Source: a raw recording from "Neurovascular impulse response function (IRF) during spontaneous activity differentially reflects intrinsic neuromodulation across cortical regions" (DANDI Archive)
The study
The authors use widefield imaging of dorsal cortex in awake, head-fixed mice to compare spontaneous neuronal calcium, release of norepinephrine or acetylcholine, and haemoglobin changes, while tracking arousal. Single cells are not resolved.

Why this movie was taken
It is one of many resting-state recordings, not chosen for its content; no stimulus is given. Female Thy1-jRGECO1a mouse with GRAB-ACh, windows over both hemispheres, anterior up (may be rotated or mirrored). Left: neuronal calcium (jRGECO1a), -6.4 to +8.1% dF/F. Middle: acetylcholine sensor, -3.3 to +4.5% dF/F. Right: total haemoglobin (blood volume; dilating vessels brighten), -2.5 to +2.6 uM. All show the same field; brighter is above each pixel's clip median, darker below; slow offsets are thus relative. Black is outside the mask. The excerpt lasts 54 s, 0.3 s per frame; middle and right are sampled every 0.6 s with one frame interpolated between. Fluorescence is corrected for haemoglobin absorption, but vessel artefacts can remain; motion and bleaching were not corrected for this movie. Pupil stays at 21-29% of eye diameter (largest at 0-2 and 26-30 s); whisking is highest at 26-28 s, body movement at 12-16 s. No spatial scale.

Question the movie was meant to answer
How do spontaneous calcium, acetylcholine and blood volume vary over the cortex, and does their relationship depend on arousal?

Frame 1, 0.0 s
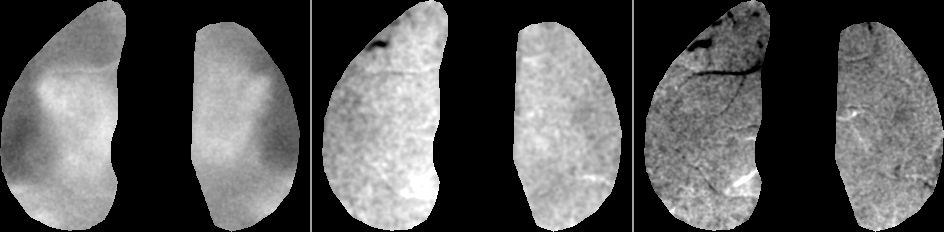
The dorsal cortex of an awake mouse is filmed here as three interacting systems. Thy1-expressing neurons, mostly pyramidal cells, carry jRGECO1a, so calcium reports pooled spiking and synaptic activity, including that of superficial dendrites and axons. Cholinergic axons, known to arise mainly in the basal forebrain, release acetylcholine that GRAB-ACh detects. Pial and parenchymal vessels set total haemoglobin, and in other work dilation lags local neuronal activity by about a second or more. With no stimulus given, the recording asks how these signals covary as arousal drifts.

At the start, neuronal activity is regionally divided and roughly mirrored across the hemispheres: calcium is above its median through medial and central cortex but low in a lateral territory, probably lateral somatosensory cortex, and subdued frontally. Such symmetry fits callosal and shared subcortical coupling. Acetylcholine is raised more diffusely, consistent with the relatively large pupil, though uncorrected bleaching could also lift early values. Its brightest posteromedial patch overlaps a bright vessel-like haemoglobin feature, so it may be partly a vascular artefact. Blood volume is mostly near or slightly below median, with one frontal transverse vessel well below it, so no widespread dilation accompanies the calcium pattern yet.

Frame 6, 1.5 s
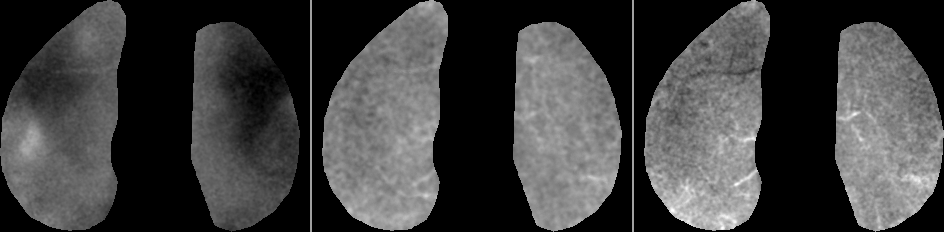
Cortical activity shifts from medial to lateral territory, then gives way to a widespread lull, all within about 1.5 s. Medial calcium fades by 0.6 s. By 0.9 s the lateral margins of both hemispheres are active, one much more strongly. There the activity contracts into a patch, probably in lateral somatosensory cortex, while by 1.5 s calcium is well below median across the opposite centrolateral cortex and in front of the patch. The last drop takes only about 0.3 s, so it probably reflects a coordinated loss of synaptic drive, perhaps a brief down-state-like lull, rather than vascular change. The unequal patch shows that bilateral coupling is incomplete.

Blood volume rises by about 1 uM over the whole cortex at 0.6 s and has mostly fallen back by 1.5 s, lingering posteriorly in one hemisphere. A change this fast and uniform is more likely systemic, or motion, than a delayed local response to the medial activity. Acetylcholine does not follow it: it declines gradually and almost uniformly, consistent with waning cholinergic tone or bleaching. Its posteromedial patch reduces to streaks matching the vessels, supporting partial vascular contamination.

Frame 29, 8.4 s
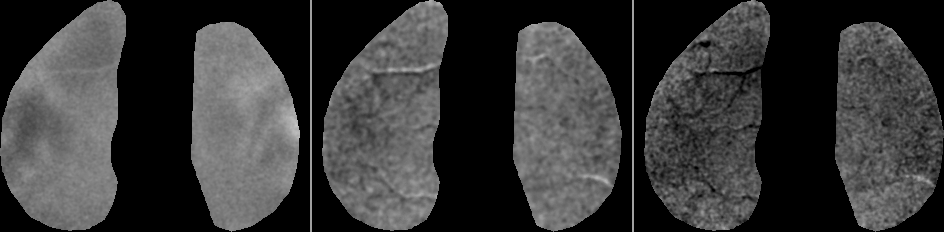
Cortical neurons first fall almost everywhere into a brief lull, then switch repeatedly between lateral and central activity before settling close to their median. At 2.4 s nearly the whole cortex, posterior areas included, is more than 2% below median, deeper and wider than the lull at 1.5 s, and it recovers within 0.3-0.6 s. So fast and bilateral a loss fits a synchronized withdrawal of synaptic drive. By 3.9 s both anterolateral margins are active while central cortex is quieter. At 4.8 s the centre is active and anterolateral activity has dropped, and at 6.0 s the margins are active again around a deep central trough. These roughly one-second reversals are largely mirrored, fitting slow synchronized fluctuations coupled through callosal or thalamic pathways.

Blood volume is raised anterolaterally at 6.0 s, resembling calcium 1.5-2 s earlier and so possibly neurovascular dilation, although the same margins were active at several moments. It rises more widely by 7.2 s, then falls below median at 8.4 s. Acetylcholine rises in similar places and also eases, suggesting shared drive or imperfect haemoglobin correction. Its recovery by 7.2 s argues against bleaching alone explaining the earlier decline. The transverse vessel, bright in the acetylcholine signal but dark in haemoglobin at 8.4 s, is probably artefact.

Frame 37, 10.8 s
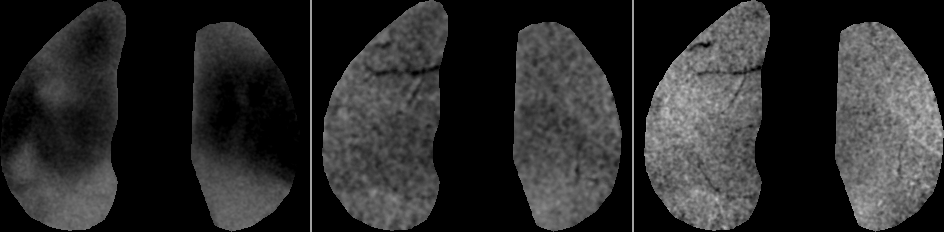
Cortical neurons alternate between lateral and central activity, then fall into the deepest lull so far. The lateral margins of both hemispheres activate by 8.7 s, somewhat more strongly in the hemisphere whose margin was still active at 8.4 s. That margin then stays active through 9.3 s while frontal and anterolateral cortex of the opposite hemisphere falls silent, a largely one-sided lull. Both margins are active at 9.6 s, and by 9.9 s central cortex is active while they are low. By 10.8 s calcium has dropped by 4-6% below median through frontal, central and lateral cortex of both hemispheres but only about 1% posteriorly, probably in visual areas. This fits a synchronized, down-state-like loss of drive that spares some networks.

Blood volume returns toward median as calcium falls, most clearly laterally. This is possibly dilation following the lateral activity about 0.6-2 s earlier. Blood absorption is unlikely to explain the calcium loss, since the larger haemoglobin rise at 0.6 s brought no such fall. Acetylcholine stays low, consistent with low cholinergic tone or residual haemoglobin crosstalk. The transverse vessel's reversal in the sensor signal, while its haemoglobin stays low, further supports artefact.

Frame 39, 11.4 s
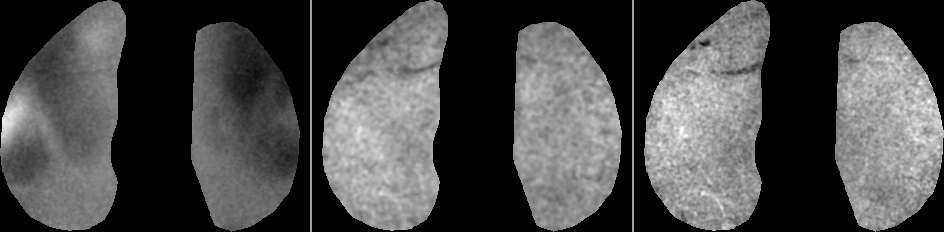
Cortical neurons begin to leave the lull within 0.3 s and are near median in most areas by 0.6 s; their recovery starts bilaterally before becoming lopsided. At 11.1 s both anterolateral margins activate, probably lateral sensorimotor cortex, while central cortex is still silent and posterior calcium dips slightly, most clearly in one hemisphere; there, posterior cortex may have joined the lull late and weakly rather than been spared. By 11.4 s anterolateral activity has gone. One hemisphere instead has a strong patch farther back on its lateral margin, with a thin band running posteromedially around a quieter territory, while the opposite frontal and lateral cortex is low. This could be a wave moving backward or successive recruitment of connected areas; 0.3 s sampling cannot separate them.

Acetylcholine rises almost everywhere over 0.6 s, far more uniformly than calcium. This may be a broad cholinergic pulse shortly before the movement period, but blood volume also rises widely, most laterally, so incomplete haemoglobin correction could contribute. The blood volume rise probably reflects earlier lateral activity, since the new patch is too recent.

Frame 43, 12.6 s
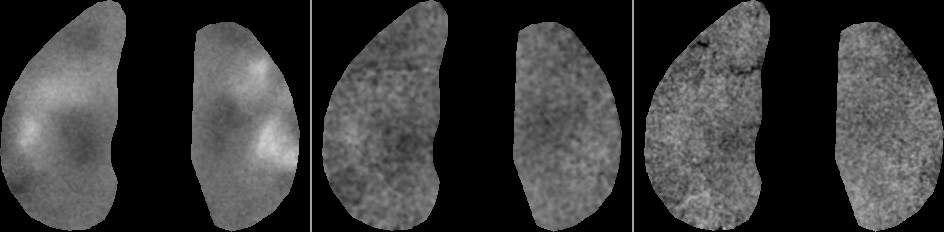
Neurons in lateral cortex, probably somatosensory, activate in alternating hemispheres and then together. The earlier patch fades by 11.7 s as its counterpart in the opposite hemisphere rises, becoming strong at 12.0 s. At 12.3 s the first side dominates again, and by 12.6 s both patches are active with anterolateral cortex, around a quieter central-medial territory. These roughly 0.3 s handovers suggest matched areas driven separately, or loosely linked across the callosum, before being co-recruited. The bilateral state falls within the period of body movement, so sensory feedback or motor-related input may contribute, though patches appeared before it.

Acetylcholine and blood volume both drop broadly by 12.0 s and stay low, without following the alternation. This shared fall strengthens the case for haemoglobin crosstalk over a cholinergic pulse. It also weakens my earlier reading of the 11.4 s blood volume rise as local dilation: a change this brief and widespread is more likely systemic, or pulsation or motion undersampled at 0.6 s.

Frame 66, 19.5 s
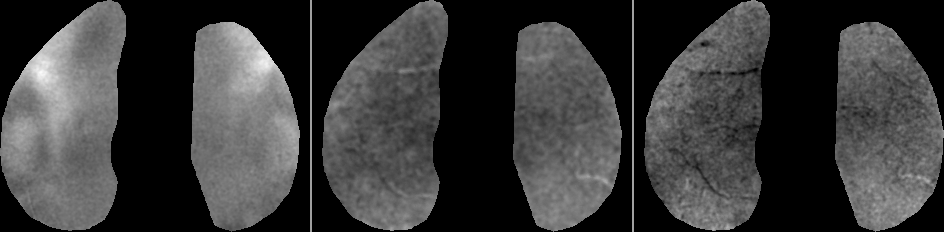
Lateral cortical neurons burst strongly on both sides near the end of the movement period, and lateral vessels then fill with blood. At 15.0 s lateral and anterolateral activity is lopsided. At 15.9 s and again at 16.5 s both lateral margins, probably somatosensory, fire strongly, more so in one hemisphere, separated by a broad lull at 16.2 s. By 16.8 s activity has jumped to anterolateral cortex and the stronger lateral territory is deeply silent. By 17.1 s both lateral margins are low while medial and posterior cortex recovers, and at 19.5 s both anterolateral areas, probably sensorimotor, are active again.

Blood volume rises laterally and anterolaterally by 16.8 s and peaks around 17.4 s, about 0.9-1.5 s after the bursts and somewhat more strongly on the side that fired more. This is good evidence of local neurovascular coupling, with movement possibly adding to it. Lateral calcium is then low, but at 16.8 s anterolateral cortex has a similar haemoglobin rise with high calcium, so absorption alone does not explain the silence.

Acetylcholine rises over the whole cortex by 13.2 s, during the movement, with little change in blood volume, possibly modest cholinergic release. Later it varies roughly with haemoglobin, leaving crosstalk unresolved.

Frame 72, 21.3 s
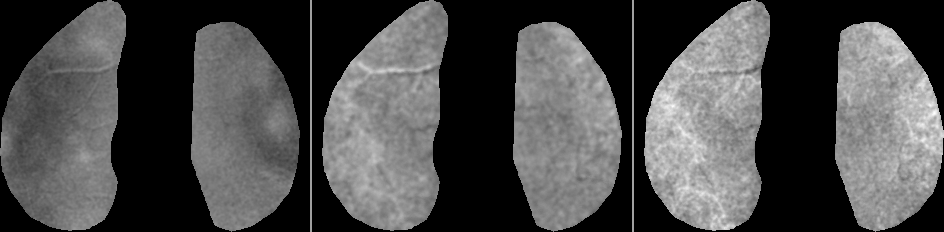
Lateral cortical neurons, probably somatosensory, alternate between activity and silence in both hemispheres, then join a broader, milder lull. At 19.8 s activity has left the anterolateral areas for the lateral margins, around a central trough far deeper in one hemisphere. By 20.1 s lateral territory is low on both sides. It rebounds at 20.4 s, far more strongly in one hemisphere, and stays active at 20.7 s while anterolateral cortex is subdued, then falls below median by 21.0 s. These largely mirrored reversals fit shared thalamic or callosal drive with alternating synaptic excitation and withdrawal.

Blood volume is already rising laterally by 19.8 s, before the strong rebound, so earlier activity or a systemic change must have begun it; the rebound could only add later. Acetylcholine rises more evenly and mostly later, by 21.0 s, which argues against pure haemoglobin crosstalk. By 21.3 s the transverse vessel also appears in calcium, so motion or imperfect correction may contribute to the final lull.

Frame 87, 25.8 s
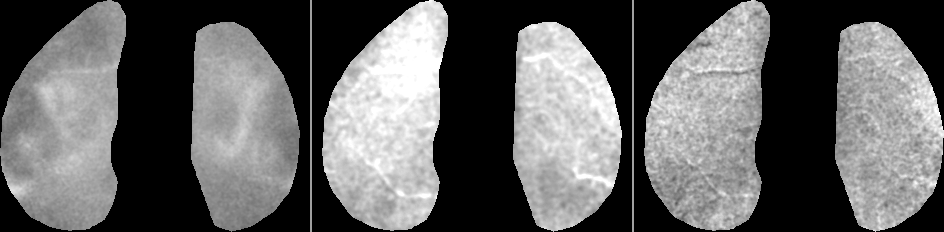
Cortical neurons swing from strong central activity into one of the deepest lulls so far, then calcium and acetylcholine rise together as arousal begins. Central cortex activates on both sides by 23.4 s while most of the lateral margin is low. Within 0.3 s this collapses: at 23.7 s frontal and anterolateral cortex is 4-6% or more below median in both hemispheres, and lateral and central cortex joins mainly in one, while posterior cortex is largely spared. So sudden a fall again fits synchronized loss of drive. By 24.3 s lateral patches are active on both sides, probably somatosensory. By 25.5-25.8 s calcium lies above median over most of the cortex, with matching bands on the two sides, a tonic elevation unlike the earlier see-saw.

Acetylcholine is low during the strong central activation, so that event needs no cholinergic rise. It climbs from 24.0 s, at first together with blood volume, then surges by 25.8 s just before peak whisking and as the large-pupil period begins. The surge spans both hemispheres and is strongest frontal-medially in one. Blood volume peaks at 25.2 s and falls during the surge. This makes the surge the best evidence so far for real cholinergic release, although the sharp vessel lines probably remain artefact.

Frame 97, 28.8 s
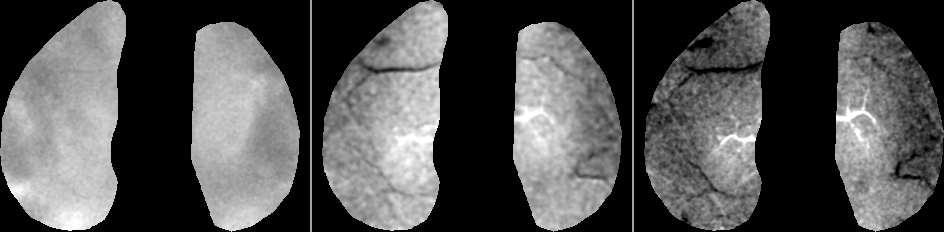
Neurons across nearly the whole dorsal cortex raise their activity together during the whisking bout, the largest and longest calcium rise so far, and medial vessels then fill with blood. Calcium climbs steeply by 26.4 s and peaks around 27.0 s, about 7-8% above median centrally and 3-5% laterally; only small lateral patches stay near median. It is still about 3% up at 28.2 s, and posterior cortex, probably visual, peaks separately at 28.8 s. Its central focus differs from the even acetylcholine signal, so sensor bleed-through alone is unlikely.

Branching medial vessels, probably pial arteries, and surrounding tissue start gaining haemoglobin by 27.6 s and are fullest at 28.2-29 s, 1-2 s after the calcium peak, which suggests neurovascular dilation. Lateral cortex instead loses blood volume from 27.6 s although its calcium is still raised, perhaps through arousal-linked vasoconstriction or redistribution; frontal cortex and the transverse vessel follow by 28.8 s. Paired light and dark vessel edges at 27.0 s also indicate motion.

Acetylcholine stays high through 27.0 s while haemoglobin is only slightly raised, supporting real release. From 27.6 s its medial contrast and vessel lines copy haemoglobin and are probably crosstalk, but a diffuse elevation of nearly 2% remains.

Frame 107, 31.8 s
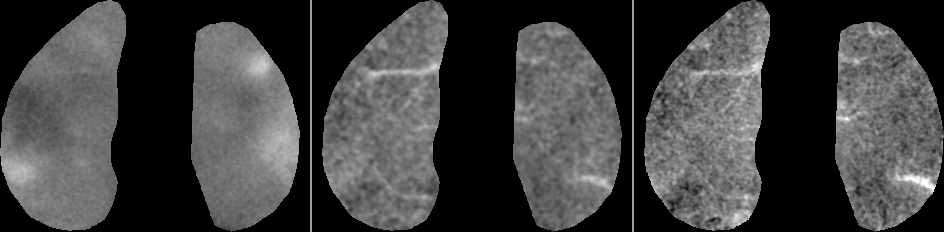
Cortical neurons resume lateral-to-central alternation as the large-pupil period ends, on a background that stays slightly above median. Both lateral margins activate by 29.4 s and weaken within 0.3 s. Central cortex is active on both sides at 30.0-30.3 s, and lateral patches return by 31.2 s, are strongest at 31.5 s and persist at 31.8 s beside a moderate lateral dip in one hemisphere.

Blood volume falls across the cortex to a low at 30.0 s, then rebounds by about 2 uM within 0.6 s and stays high until 31.2 s. So fast and widespread a reversal is more likely systemic, or partly motion, than local dilation. The medial vessels still stand out at 30.6 s and then fade. The transverse vessel, its branch and a posterolateral vessel switch from low to high haemoglobin in the same step; veins filling after upstream arterial dilation remain possible.

Acetylcholine drops sharply between 28.8 and 29.4 s while mean blood volume hardly changes, which supports genuinely falling cholinergic tone. It is near median by 30.0 s. Its small rise by 31.2 s accompanies the haemoglobin rebound and may be crosstalk.

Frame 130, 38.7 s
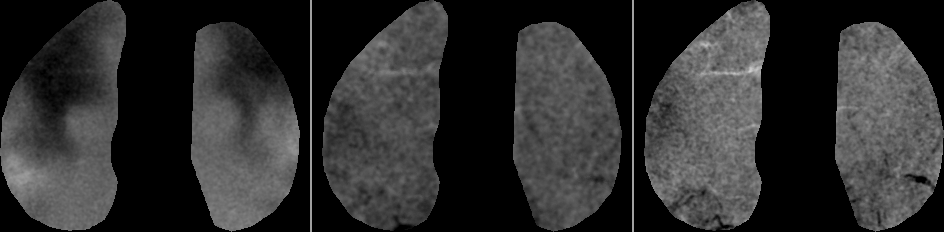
Frontal and anterolateral neurons fall into a synchronized lull after more lateral-central alternation; it is shallower and more restricted than the one at 10.8 s. Calcium is high centrally on both sides at 33.9-34.2 s, in paired anterolateral spots at 36.3 s and along both lateral margins at 37.5 s. Lateral and frontal calcium is already low by 38.4 s, mainly in one hemisphere, and by 38.7 s it has collapsed frontally and anterolaterally in both, reaching into central cortex but sparing posterior and medial-central territories. The lull covers about two fifths of the cortex, against about four fifths at 10.8 s. The mirrored, sharply bounded trough suggests shared withdrawal of drive, probably a down-state-like pause. Haemoglobin lacks this pattern, so absorption is an unlikely cause.

Blood volume dips at 35.4 s, deepest laterally, 1.5-2 s after lateral calcium was low, then rises frontally and anterolaterally by 37.2-37.8 s, about 1-1.5 s after the paired spots. Both fit neurovascular lag loosely, over broader, perhaps systemic changes. Acetylcholine is lowest around 36.6 s although haemoglobin has partly recovered, favouring low cholinergic tone.

The posterolateral vessel darkens while the transverse vessel stays bright, weakening my suggestion of shared venous filling.

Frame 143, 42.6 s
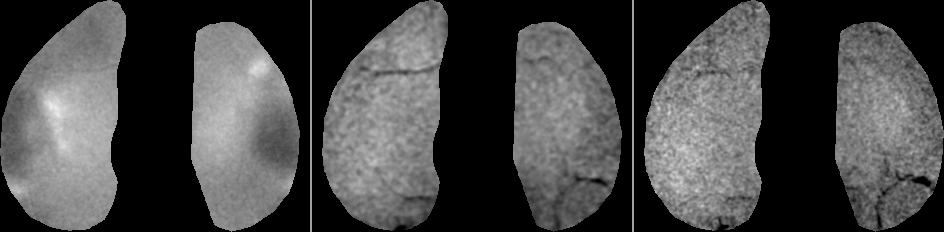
Cortical neurons fall into a second, broader dip of the lull, recover unevenly, then return to lateral activity followed by central activity. Calcium partly recovers centrally at 39.0 s, but at 39.3 s the trough is wider than at 38.7 s and takes in medial-central cortex of one hemisphere, while that side's lateral margin is active. So the sparing of medial-central cortex did not last. At 39.6 s posterior cortex, probably visual, is active on both sides, and by 39.9 s the rest is near median. From 40.8 to 42.0 s lateral activity is mostly stronger in the same hemisphere, but it is broken by a bilateral frontal and anterolateral lull at 41.1 s and by lateral silence on both sides at 41.7 s. By 42.6 s lateral neurons are quiet and central cortex activates, sharpened into a narrow band in one hemisphere, with a small anterolateral spot opposite, so the swing is bilateral but not strictly mirrored.

Frontal and anterolateral blood volume falls by 40.8 s, 1.5-2 s after the lull there, and lateral-central haemoglobin rises at 42.6 s after the lateral activity. Both fit delayed neurovascular coupling, over broader fluctuations.

Acetylcholine drops at 42.0 s and rebounds within 0.6 s. Vessels darken sharply in it and haemoglobin, and faintly in calcium, so motion or crosstalk is likelier than a cholinergic pulse.

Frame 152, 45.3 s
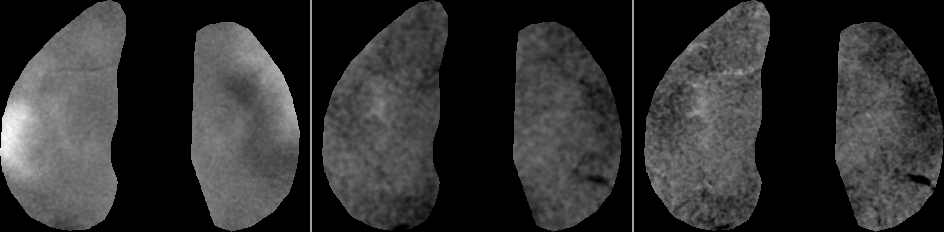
Cortical neurons keep alternating between lateral and central activity, re-using the same central band, before central cortex falls silent. Both lateral margins and anterolateral areas fire at 43.2 s. By 43.5 s activity has returned to the central band, most strongly in one hemisphere, while lateral cortex is low. The band's near-identical position at 42.6, 43.5 and 43.8 s suggests a fixed circuit, probably sensorimotor, rather than a freely drifting wave. A medial-central dip at 44.4 s becomes paired central troughs by 45.0 s, probably withdrawn synaptic drive, as lateral neurons activate. By 45.3 s they fire strongly on one side, while a trough lingers opposite.

Blood volume rises sharply over the central band at 44.4 s, about 0.9 s after its peak, and remains locally raised as lateral haemoglobin falls. This is among the clearer signs of local neurovascular coupling here, although the transverse vessel's abrupt reversal suggests added motion or a systemic change. Acetylcholine shows the same central patch and vessel lines, so that rise is probably crosstalk; its later diffuse fall may include waning cholinergic tone.

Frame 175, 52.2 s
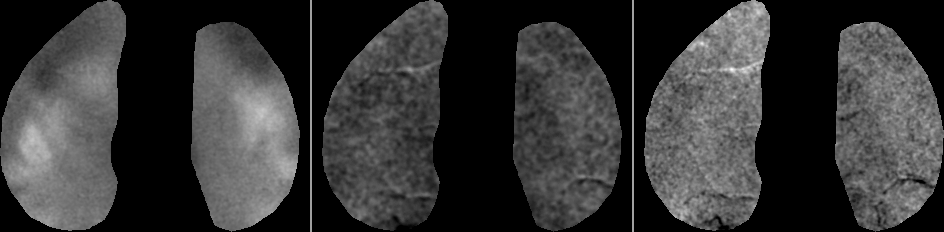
Cortical neurons continue swinging between central and lateral activity, and one hemisphere briefly falls silent almost alone. Central-medial neurons are active on both sides at 46.5 s while frontal and anterolateral cortex falls silent; one lateral patch, strongly active at 45.3 s, drops with a sharp edge, suggesting areal circuitry, probably barrel cortex, rather than a smoothly spreading wave. At 48.0 s lateral, anterolateral and frontal cortex of one hemisphere drops 4-5% below median while the opposite lateral margin stays near median, so a down-state-like lull need not be shared across the midline. Central cortex then goes silent by 48.6 s, deeper in that same hemisphere. Both sides recover in broad lateral-central bands by 49.8 s and centrally at 50.1 s, and discrete lateral patches are active at 52.2 s as anterolateral drive drops again.

Blood volume rises centrally by 47.4 s but stays lower anterolaterally, resembling calcium 0.9-1.2 s earlier and supporting local neurovascular coupling. The rise at 51.0 s, central and frontal, follows the 49.8-50.1 s activity by about 1 s, though a broader vascular change probably contributes.

Acetylcholine reaches its lowest level so far at 46.2 s, then rises with haemoglobin around 47.4 and 51.0 s, so crosstalk is likely and no surge like that at 25.8 s appears. Large calcium swings evidently need none.

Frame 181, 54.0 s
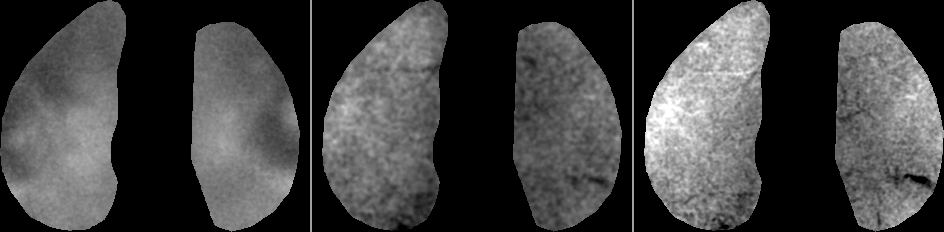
Lateral neurons fire on both sides, then split into separately driven areas before activity moves to central cortex. At 52.5 s both lateral margins are active behind a deep oblique trough. By 52.8 s the posterolateral patches, probably barrel cortex, fall silent, and at 53.1 s they stay low while adjoining anterolateral cortex fires strongly. This mirrored, sharply bounded contrast supports areal circuitry over a smooth wave. Activity spreads into lateral-central cortex by 53.4 s, mainly in one hemisphere. By 53.7 s both lateral and frontal territories are silent while central cortex is active, and this swing weakens by 54.0 s.

Lateral blood volume begins rising by 52.8 s, too early to follow the 53.1 s peak, so activity at or before 52.2 s or a systemic change probably started it. By 54.0 s it is highest in the hemisphere with broader recent activity, fitting added neurovascular dilation. The acetylcholine sensor brightens modestly in similar lateral places, so crosstalk remains likely; the transverse vessel's opposite sign in the two signals is again artefact.

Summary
In this awake mouse, cortical neurons continually redistributed their activity between lateral cortex, probably somatosensory, and central sensorimotor territory, often within 0.3-1 s. The patterns were usually mirrored, fitting callosal or shared thalamic drive, but sometimes lopsided (11.4-12.6 s, 48.0 s). Brief widespread lulls recurred, deepest at 2.4, 10.8 and 23.7 s, with smaller ones at 38.7-39.3 and 48.0 s. All but the first largely spared posterior cortex, and they resembled synchronized withdrawal of synaptic drive. The swings continued through body movement (12-16 s). During whisking (26.4-28.8 s) they gave way to the largest event, a calcium rise over nearly the whole cortex, then resumed by 29.4 s.

Acetylcholine varied more slowly and diffusely. It climbed from 24.0 s, surged at 25.8 s just before peak whisking as the large-pupil period began, stayed raised until about 28.8 s and fell sharply by 29.4 s, probably following basal forebrain output. Lower late values could partly reflect bleaching.

Blood volume combined fast widespread changes (0.6 s, 11.4 s, 30.0-30.6 s), probably systemic or partly motion, with local rises about 1 s after neuronal activity, as laterally at 17.4 s, in medial vessels at 27.6-28.8 s and in the central band at 44.4 s.

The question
The movie answers this partly. Calcium varies fastest and most regionally, acetylcholine is broadest, and blood volume mixes both scales. Once the signal common to the whole cortex is removed, local blood volume follows local calcium by 0.9-1.2 s, weakly (r about 0.24) but well above shuffled data, and two other recordings, one from this mouse, show the same lag. This resembles the 1.16 s lag and peak correlation of 0.24 between multi-unit activity and haemoglobin in awake resting mice [PMC7758068]. Cortex-wide means show no such relation. Acetylcholine and calcium rise together in the arousal episode; without it and the first 2 s their global correlation falls from 0.56 to 0.22, and large calcium swings need no acetylcholine rise (23.4 s). At 25.8 s acetylcholine rises as haemoglobin falls, the best sign of arousal-linked release; elsewhere the two move together without delay, so crosstalk remains likely. Whether arousal changes the coupling is not answered: lateral cortex lost blood volume at 27.6 s while its calcium was raised, but there is essentially one distinct arousal episode.

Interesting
1. Calcium patches and bands recur in nearly fixed places with sharp edges (42.6-43.8, 52.8-53.1 s). Fixed areal circuits may take turns, perhaps through mutual inhibition or alternating thalamic input. I am fairly sure of the recurrence, unsure of the mechanism. Map barrel and motor areas, image faster, and silence one area.

2. Matched lateral areas sometimes fire in turn before firing together (11.4-12.6 s), and one hemisphere can fall silent almost alone (48.0 s). In other mice, callosal activity and the correlation between the two barrel cortices fall during whisking [PMC8253780], but whisking was low at both moments here, so each side may instead follow its own input. Confidence is moderate for the pattern and low for the cause. Film each whisker pad and block callosal transmission.

3. During the whisking episode medial vessels fill while lateral cortex loses blood volume despite raised calcium (27.6-28.8 s), and the acetylcholine surge is strongest frontal-medially in one hemisphere (25.8 s). Vascular tone and cholinergic output may be regionally uneven during arousal. Confidence is low, given one event, possibly uneven sensor expression and motion. Average many whisking bouts, with an acetylcholine-insensitive GRAB control and direct measurement of arterial diameter.

